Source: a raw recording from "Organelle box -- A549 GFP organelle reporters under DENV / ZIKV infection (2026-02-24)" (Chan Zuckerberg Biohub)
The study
Live A549 human lung adenocarcinoma cells, each well carrying one GFP-tagged organelle marker, were imaged in 3D on a spinning-disk confocal in two uninfected wells, a Dengue-virus well and a Zika-virus well. The collection allows organelles and cell shape to be compared across these conditions over time.

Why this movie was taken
It is one of nine Zika fields with this marker, all from well D6; fields may overlap and are not independent replicates. It was not chosen for what it shows. Left panel: GFP-tagged PEX3, a peroxisome marker, as a maximum projection that may not span the cells' whole depth, reduced in size and shown at gamma 0.7; the brightest parts can saturate. Right panel: label-free phase of the same field, one plane, reconstructed from brightfield. There are 4 frames, at 0, 6, 12 and 18 h after the first; filming began a few hours after virus was added, dose not given. Scale 0.352 µm per pixel. No channel reports which cells are infected. Cells can move, divide or detach unseen between frames. Contrast is fixed; bleaching, drift and focus are not corrected.

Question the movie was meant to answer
In a well given Zika virus, do the number, brightness or distribution of PEX3-GFP spots, or the cells' shape and number, change over 18 h, and how does this compare with the uninfected and Dengue wells?

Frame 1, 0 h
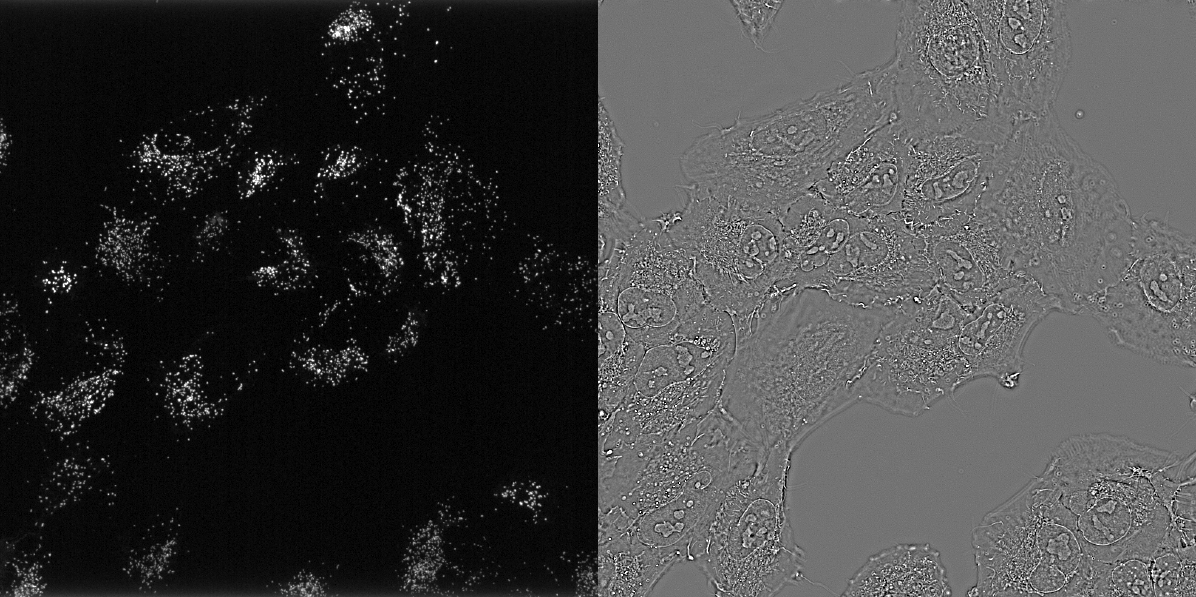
These A549 cells carry GFP on PEX3, a peroxisomal membrane protein that docks PEX19 as it delivers newly made membrane proteins, so each spot reports one peroxisome or a tight cluster. Peroxisomes shorten very-long-chain fatty acids, help make ether lipids and handle hydrogen peroxide. They multiply by growth and division or form anew, are removed by pexophagy, and move mainly along microtubules. They also carry MAVS, which relays viral RNA detection into antiviral signalling. In other work, Zika cut peroxisome number by 60–70% in fetal astrocytes by 48 h (PMC6678468). The Zika capsid protein binds PEX19, but in A549 cells it lowered peroxisome abundance even when that binding was disrupted (PMC8874546). The experiment asks whether such a loss appears here.

A few hours after virus addition, the population looks healthy: cells lie flat in a sheet with open gaps, with broad thin margins, intact nuclei and clear nucleoli, and no widespread rounding. Peroxisomes are mostly separate puncta, gathered beside nuclei in many cells and curving past one nucleus, but scattered through the cytoplasm of one large spread cell. Cells already differ: one has faint puncta over a haze, perhaps from low expression or PEX3-GFP outside peroxisomes, while the broad, thin cell bordering the central gap holds a clear loose group. Clonal or cell-cycle differences could explain this; infection cannot be read from it, so this frame is a baseline within this field, not an uninfected control.

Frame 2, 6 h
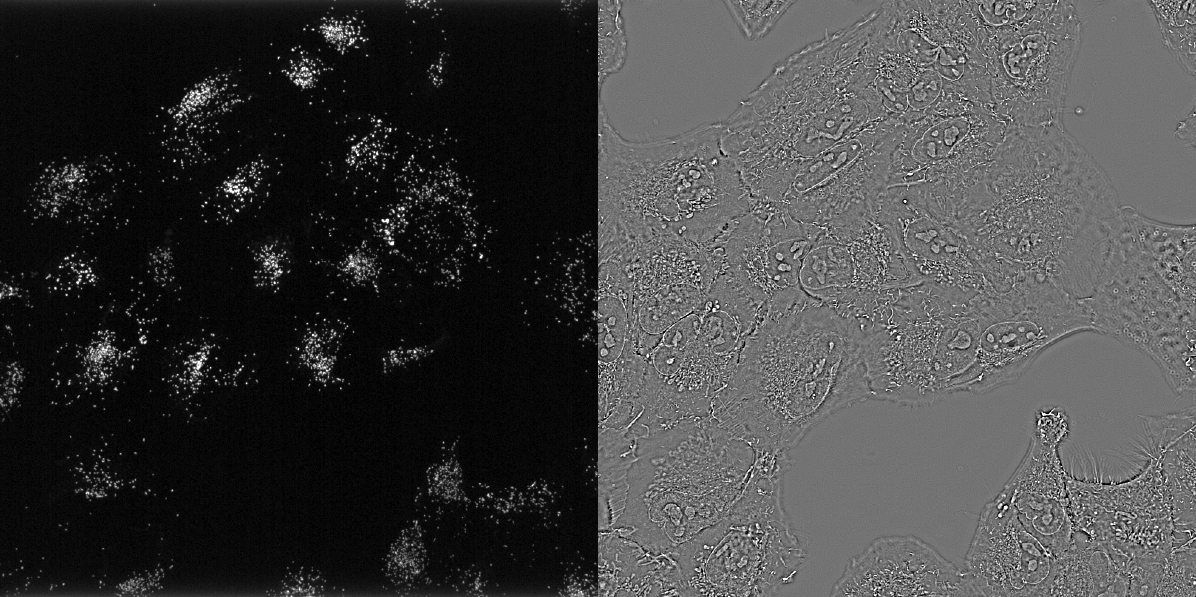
The cells keep their peroxisomes but move and change shape around them, so over these 6 h individual cells rearrange their organelles while abundance barely changes. Discrete PEX3-GFP puncta remain numerous and bright, about 5% more across the field, with no general loss of the kind reported for flavivirus infection. Several cells now hold dense clusters near the nucleus where 0 h showed arcs and longer trails, but the typical group is hardly tighter: its puncta lie a median of about 7 µm from its centre at both times. Dynein-driven transport toward the microtubule-organising centre could tighten single groups, but so could cell reshaping, and six-hour gaps make cell identity uncertain. The large spread cell keeps its peroxisomes scattered around a clear nuclear area.

The sheet has extended into open space, with cell-free area falling from about 30% to 22% of the field. A cell across the gap has narrowed to a knobbed process beside a concave, fibre-fringed edge, suggesting retraction during migration; uninfected cells in this dataset form the same structures. Intact nuclei and the lack of widespread rounding argue against general cytopathic damage; early infection remains possible.

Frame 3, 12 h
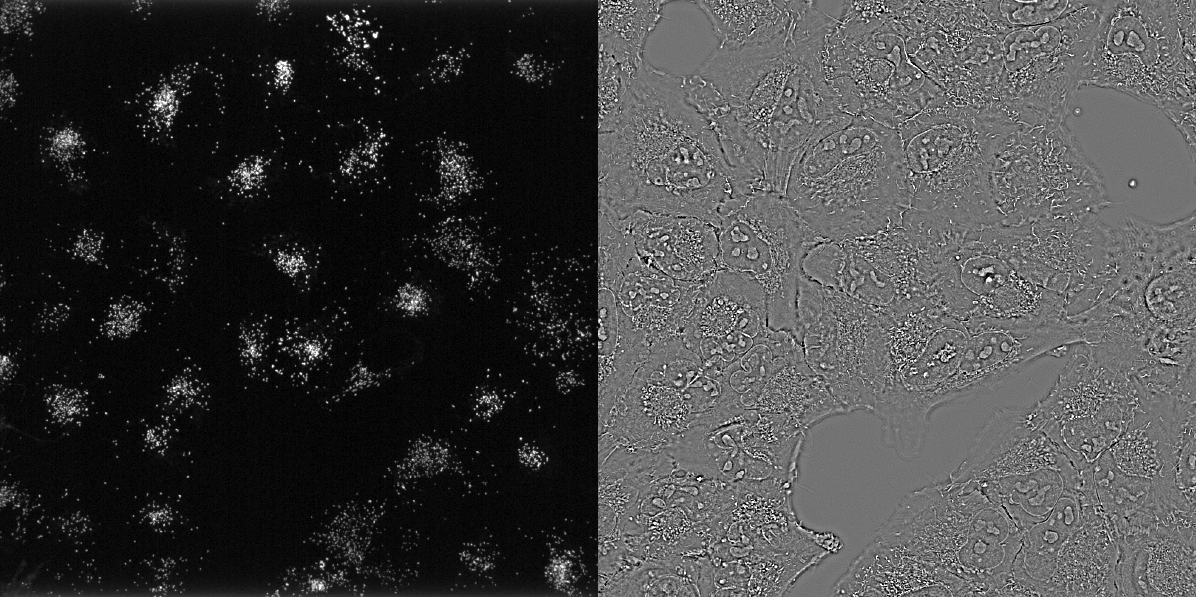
The cells are closing their gaps, and their peroxisomes now sit mostly in compact, rounded groups beside the nuclei. The cell-free area has fallen from about 22% to 8% of the field: one margin sends a thin lamella into the central gap, and cells opposite have spread into it. The earlier knobbed process is gone, while a cell at another margin now tapers to a similar knob, so extension and retraction continue together. More cells and separate peroxisome groups occupy the field, probably through division plus migration, though no division was caught.

Puncta lie a median of about 6 µm from their group's centre, against about 7 µm before. The large spread cell's scattered ring is no longer found; two denser groups lie in its place, perhaps after division or replacement by neighbours. Crowding alone is a weak explanation, because three uninfected fields closed their gaps as far by this time without similar tightening. A second Zika field did not tighten either, so a viral effect on dynein transport is only a guess. Clustering is not universal: the broad cell at the field's right edge keeps its puncta dispersed. Puncta remain discrete and abundant, and the faint cell is still faint, suggesting a stable expression difference. One cell near the top holds unusually coarse, scattered puncta, perhaps enlarged or clumped peroxisomes.

Continued spreading and intact nuclei give no sign of general cytopathic damage or widespread peroxisome loss by 12 h.

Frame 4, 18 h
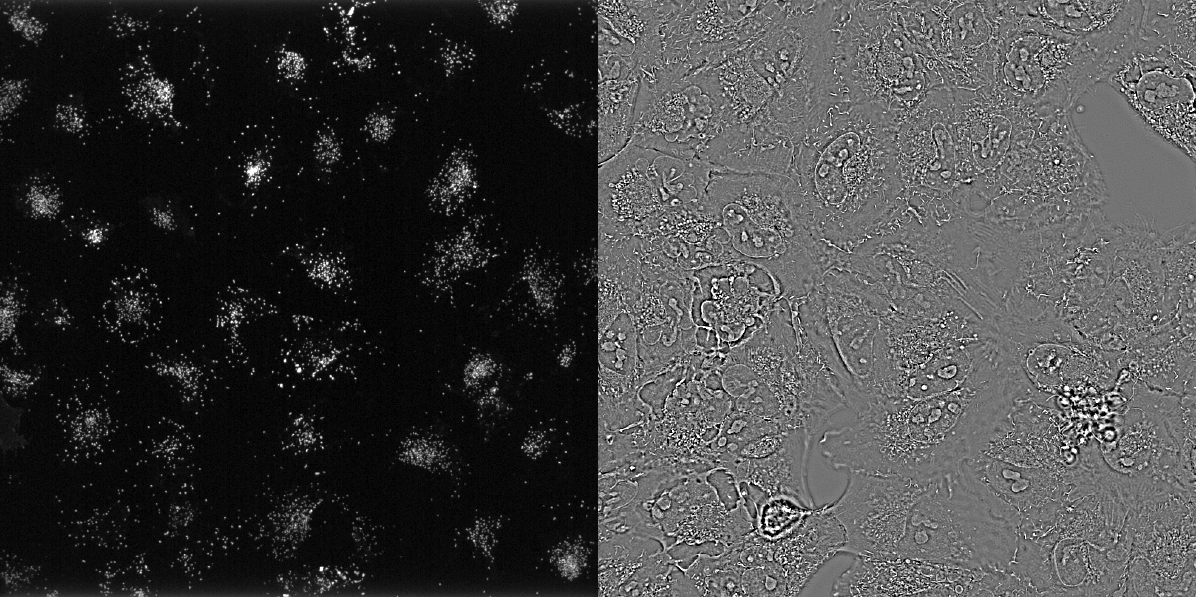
Individual cells now show stress, or possibly death, while their neighbours keep closing the sheet and retain peroxisomes. One cell has swollen, vacuole-like compartments in phase, and its peroxisomes form a central group with arcs of puncta around dark round spaces, as if pushed into the remaining cytoplasm; some outermost pockets could be gaps between cells. A cell at this place had a compact group and no vacuoles at 12 h, so if it is the same cell the change took under 6 h. In other work, Zika causes large ER-derived vacuoles and a paraptosis-like death (PMC6971992). A second Zika field also has a cell with large vacuoles at 18 h, and three uninfected fields show none as obvious, so a viral effect is plausible, but nothing here identifies the vacuoles' origin or infection.

Elsewhere, a blebbed, granular mass suggests a dying cell or its remains, and a rounded cell beside the nearly closed central gap could be dying or dividing. Uninfected fields hold rounded cells and granular masses too, so these two are not evidence of Zika.

PEX3-GFP puncta remain abundant, with no field-wide loss, although they increased less than the peroxisome groups did, so slightly fewer per cell is possible. Several groups are looser despite the fuller sheet, with puncta a median of about 6.5 µm from the centre, arguing against steady perinuclear collapse. A few coarse, bright spots near the top and in a cell nearer the centre may be clumped or enlarged peroxisomes.

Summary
Peroxisomes break down very-long-chain fatty acids, handle hydrogen peroxide and carry the antiviral adaptor MAVS. PEX3-GFP marks their membranes, so its spots show organelle position and rough abundance. At 0 h, the A549 cells were flat and healthy-looking, with mostly separate peroxisomes beside nuclei or scattered through broad cells. By 6 h, some cells held denser juxtanuclear groups, though the typical group was hardly tighter, while the sheet moved into open space and one cell narrowed to a knobbed process. By 12 h, the gaps had shrunk, more cells occupied the field, probably through division and migration, and many peroxisome groups were compact. By 18 h, the sheet was nearly closed (cell-free area about 2%, from 30%) and several groups were looser, so neither crowding nor steady perinuclear collapse explains the whole course. One cell was vacuolated, a blebbed mass suggested death, and a rounded cell could have been dying or dividing. Peroxisomes stayed discrete and abundant throughout, though their turnover cannot be seen.

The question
The movie answers this partly. Detected spots rose about 29% over 18 h and median spot brightness fell only slightly, as in uninfected fields, so there is no field-wide loss. Cell number also rose: spots per peroxisome group, a rough stand-in for spots per cell, fell by about a fifth here and nearly a third in a second Zika field. They changed between −11% and +12% in three uninfected fields and by −6% in one Dengue field. Spots per cell-covered area also fell in both Zika fields and rose in all the others. This hints at a modest shortfall per cell in the Zika well, but both Zika fields share that well, grouping is approximate and tight packing can merge spots. Distribution changed at 12 h, when puncta drew in from about 7 to 6 µm from their group centre, then partly loosened; the second Zika field did not repeat it, the Dengue field showed some tightening and the uninfected fields little. Cells spread and filled gaps in every condition. Rounded cells and granular masses also occur uninfected, but vacuolated cells like the one here were seen only in Zika fields. With infected cells unidentified, no change can be assigned to Zika.

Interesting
1. The vacuolated cell at 18 h keeps its peroxisomes, arranged around dark spaces. ER swelling, as reported for Zika (PMC6971992), or swollen endosomes could displace them. I am fairly confident of the vacuolation, not its cause. Test with ER and endolysosome markers, viral-antigen staining and frequent imaging.

2. A cell near the top holds coarse puncta at 12 h, and coarse puncta recur there at 18 h, as well as in a cell nearer the centre. They could be enlarged peroxisomes from failed fission, clumps, or an effect of high PEX3-GFP; projection overlap could mimic all three. An uninfected field also has a cell with coarse puncta, so they need not be viral. Confidence is low to moderate. Test with super-resolution or electron microscopy, catalase and endogenous PEX14 staining, and DRP1 inhibition.

3. Peroxisome packing differs between neighbours and does not tighten steadily. Cell spreading, cell cycle or the balance of dynein and kinesin transport could set it. I am fairly sure of the variation, unsure of the cause. Test by tracking single cells every few minutes, with micropatterned spread area and dynein inhibition.

